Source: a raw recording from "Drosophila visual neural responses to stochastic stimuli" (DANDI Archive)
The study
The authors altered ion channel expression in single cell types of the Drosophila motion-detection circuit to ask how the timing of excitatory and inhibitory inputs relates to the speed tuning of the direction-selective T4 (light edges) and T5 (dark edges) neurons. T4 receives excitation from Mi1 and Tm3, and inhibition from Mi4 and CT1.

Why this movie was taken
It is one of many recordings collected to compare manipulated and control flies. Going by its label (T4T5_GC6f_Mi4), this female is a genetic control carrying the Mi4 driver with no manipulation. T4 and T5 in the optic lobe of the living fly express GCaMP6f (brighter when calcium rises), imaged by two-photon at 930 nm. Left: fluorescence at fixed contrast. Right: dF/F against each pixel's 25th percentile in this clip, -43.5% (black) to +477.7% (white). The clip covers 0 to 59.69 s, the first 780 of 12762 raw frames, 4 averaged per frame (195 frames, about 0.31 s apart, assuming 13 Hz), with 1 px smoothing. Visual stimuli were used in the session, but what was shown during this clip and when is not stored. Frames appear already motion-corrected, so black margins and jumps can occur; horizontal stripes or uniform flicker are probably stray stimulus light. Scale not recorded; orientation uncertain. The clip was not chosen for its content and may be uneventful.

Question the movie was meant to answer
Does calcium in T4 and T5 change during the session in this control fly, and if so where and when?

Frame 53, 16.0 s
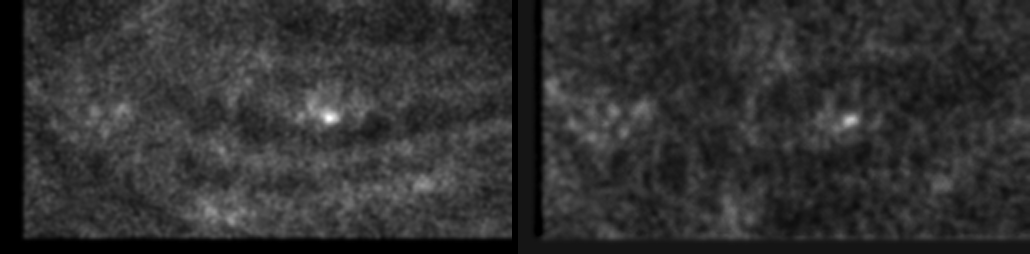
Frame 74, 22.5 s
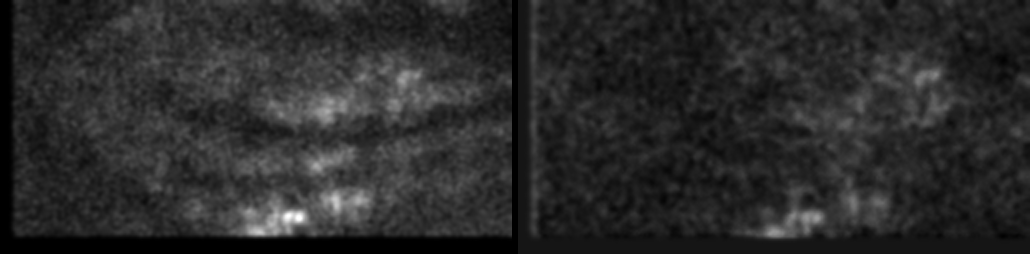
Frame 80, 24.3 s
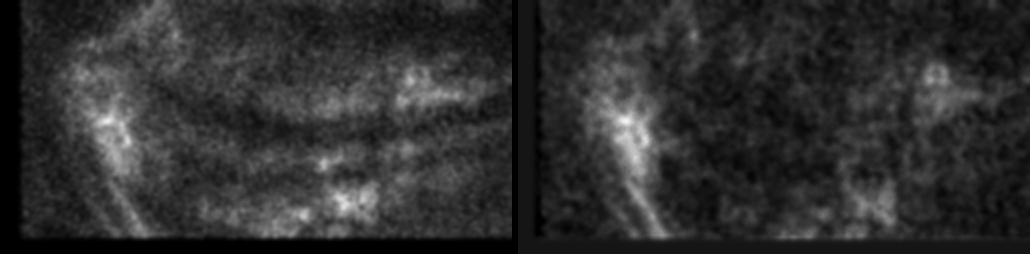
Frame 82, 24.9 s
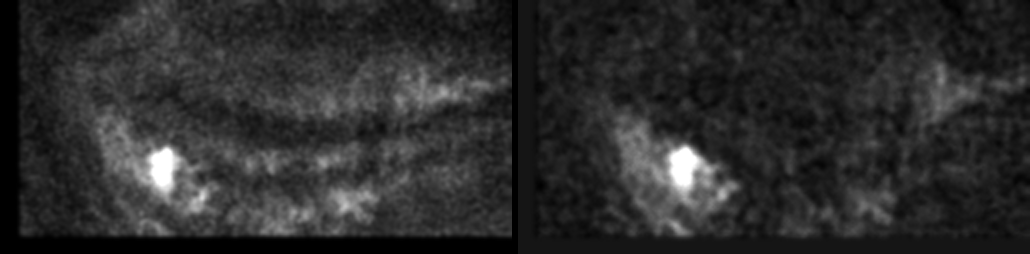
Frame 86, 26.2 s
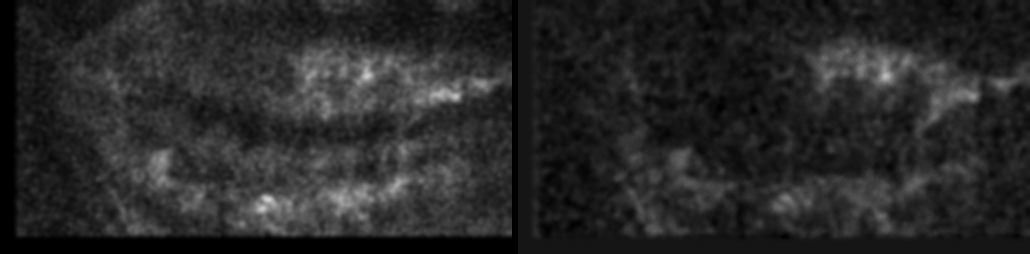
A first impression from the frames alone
The same two sites hold calcium in both bright plateaus, although the preceding sweeps ran in opposite directions. Seen: the outermost-layer patch is raised at about 15-18.5 s and again, in what looks like the same place, at about 37.5-44.3 s. The compact spot is raised at about 15-21 s and 41.5-44.3 s. Both plateaus have high, steady stray light, but the first follows the advance away from the curved end and the second the advance toward it. The patch begins to show weakly again near 57.8 s as light returns. Known: T4 and T5 are usually described by direction of edge motion. Inference: these sites may follow sustained brightness, or a stationary feature of the bright screen, more than direction. The notes describe the plateaus but do not point out that the sites are shared.

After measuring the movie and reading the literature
Two brain spots active in both bright periods
In one fly's motion-sensing brain layers, two small spots were active in both of the two bright periods filmed, although activity had just swept past in opposite directions, but about four other clear spots lasted in only one period and one shared spot switched on late, so what holds them active is unknown.

T4 and T5, the fly's direction-selective neurons, end in stacked layers, and here bands of calcium sweep along them. The first reader noticed two spots that are bright in both lit plateaus, although the preceding sweeps ran opposite ways. That is seen: 2 of about 6 clear lasting regions, in 2 of 2 plateaus, in one fly. After alignment and background subtraction the spot beside the gap is 9.8 and 9.2 SD above rest, the outer patch 10.6 and 9.3 SD; same-layer flanks give a similar answer. Overlap exceeds all 2000 translations, but sites and windows were chosen after viewing.

The decisive tests for the cause could not be run: no stimulus log, later raw frames, eye record or calcium-insensitive marker was available. What follows is inference.

Fronts run one way at 12-14 and 24-26 s, the other way at 33-35 and 45-48 s, and background light starts to rise or fall about every 12 s. A light edge then a dark edge, in two opposite directions, would do this. A plateau would then be the mostly lit part of an edge presentation, not a period free of stimulus.

Brightness rather than direction explains only part. Both spots rest in both later dark periods. But the gap spot fires at 33 s before the field brightens, subsides, and jumps at 41.5 s under flat background while other sites dim; in plateau 1 it fades gradually. The patch does not exceed its flanks at the first light rise. About 4 of 6 regions, including the strongest of plateau 2, last in one plateau only, and maps correlate 0.04-0.38 between plateaus. Light may be permissive; it does not select the site.

Repetition is weak. The two-site pattern repeats in 0 of 5 other flies; one similar plane has a single outer patch active in both plateaus, intermittently. The other four are poor tests.

Averaging and smoothing cannot create a spot-specific rise, but they hide the speed of the step, and one plane cannot show that the same cells recur. The short excerpt leaves two plateaus, so chance remains. Axial motion is unlikely: quiet tissue keeps its structure, though less perfectly than at rest.

I favour edge-evoked responses followed by local activity in some lit columns (about 50%). Stationary contrast seen through gaze shifts is the main rival; such eye movements excite downstream cells. The nearest opened paper shows T4/T5 responses to uniform flashes and a sustained Mi1 response. What is left is a modest single-fly recurrence. The source paper could not be opened.

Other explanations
1. Stationary contrast (screen border, slow or stalled edge) seen through gaze shifts. For: a few fixed sites; coordinated step at 41.5 s, S up and others down; HS/VS cells respond to sub-degree retinal saccades over a grating. Against: frame-to-frame changes at S and P are uncorrelated (0.10, -0.13), though single gaze steps are not excluded. About 30%; needs an eye record.
2. Spontaneous or chance recurrence in excitable terminals: only two plateaus. Overlap beats the null, but windows and sites were chosen after viewing. About 13%.
3. Tissue motion. S is the brightest resting spot, and shifts of several display px occur near plateau 1, but signals survive alignment and quiet-tissue structure keeps slope 0.95-1.01, r 0.85-0.89 in plateaus. Adverse: that r is below 0.97 for the baseline windows (which partly define the template) and 0.90-0.91 in troughs, and whole-patch similarity falls to 0.54 near 46.8 s as a front crosses. About 5%.
4. Stray light as sole cause. Rejected by local flank subtraction (weakest value S 2.7 SD at 37.5-41 s). About 2%.

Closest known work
Nearest: PMC13211874 (opened): T4/T5 terminal calcium during 5 s full-field ON/OFF flashes, i.e. light without motion, suppressed by C2/C3; Mi1, a T4 input, shows a transient then a sustained plateau to light. Same: T4/T5 terminals respond to light without motion and an input stays raised. Differs: cell averages under uniform flashes. Left as new: the same two sites active in 2 of 2 bright plateaus after opposite sweeps, in one fly, while other sites are not.
PMC10103069 (opened): small retinal saccades over stationary scenes excite HS/VS cells; weak, opposite-sign response on a uniformly lit screen; downstream electrophysiology.
PMC8769539 (opened): T4/T5 terminals imaged with ON/OFF edges at 20 deg/s; direction tuning; no lasting-site result in the passages read.
PMC8371135 (opened): Tm9 and T5 properties correlate for static and moving stimuli.
PMC6917495 (opened): T5 voltage responses to static flashes and gratings.
PMC7069908 (opened): review noting residual sustained components in inputs to motion-sensing neurons.

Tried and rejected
Stray light as sole cause. Lateral drift: alignment raised sharpness 64.96 to 66.97, the wrong sign lowered it to 60.99. Axial shift: made unlikely, not excluded. Common fast gaze jitter: no S-P coupling; single gaze steps remain open. Trough-trough map correlations are negative largely because both troughs form the baseline; not used.
Processing: frames average 4 raw frames (0.31 s) with smoothing, so the speed of the 41.5 s step is not resolved. They cannot create a rise confined to one spot. A single plane and low resolution mean 'same site' may be different overlapping terminals, not the same cell. The excerpt (780 of 12762 raw frames) leaves only two complete plateaus, so recurrence could be chance. The dF/F panel was not used for measurement; display values were converted back to raw units.
A check failed on a library option and was replaced by a check.

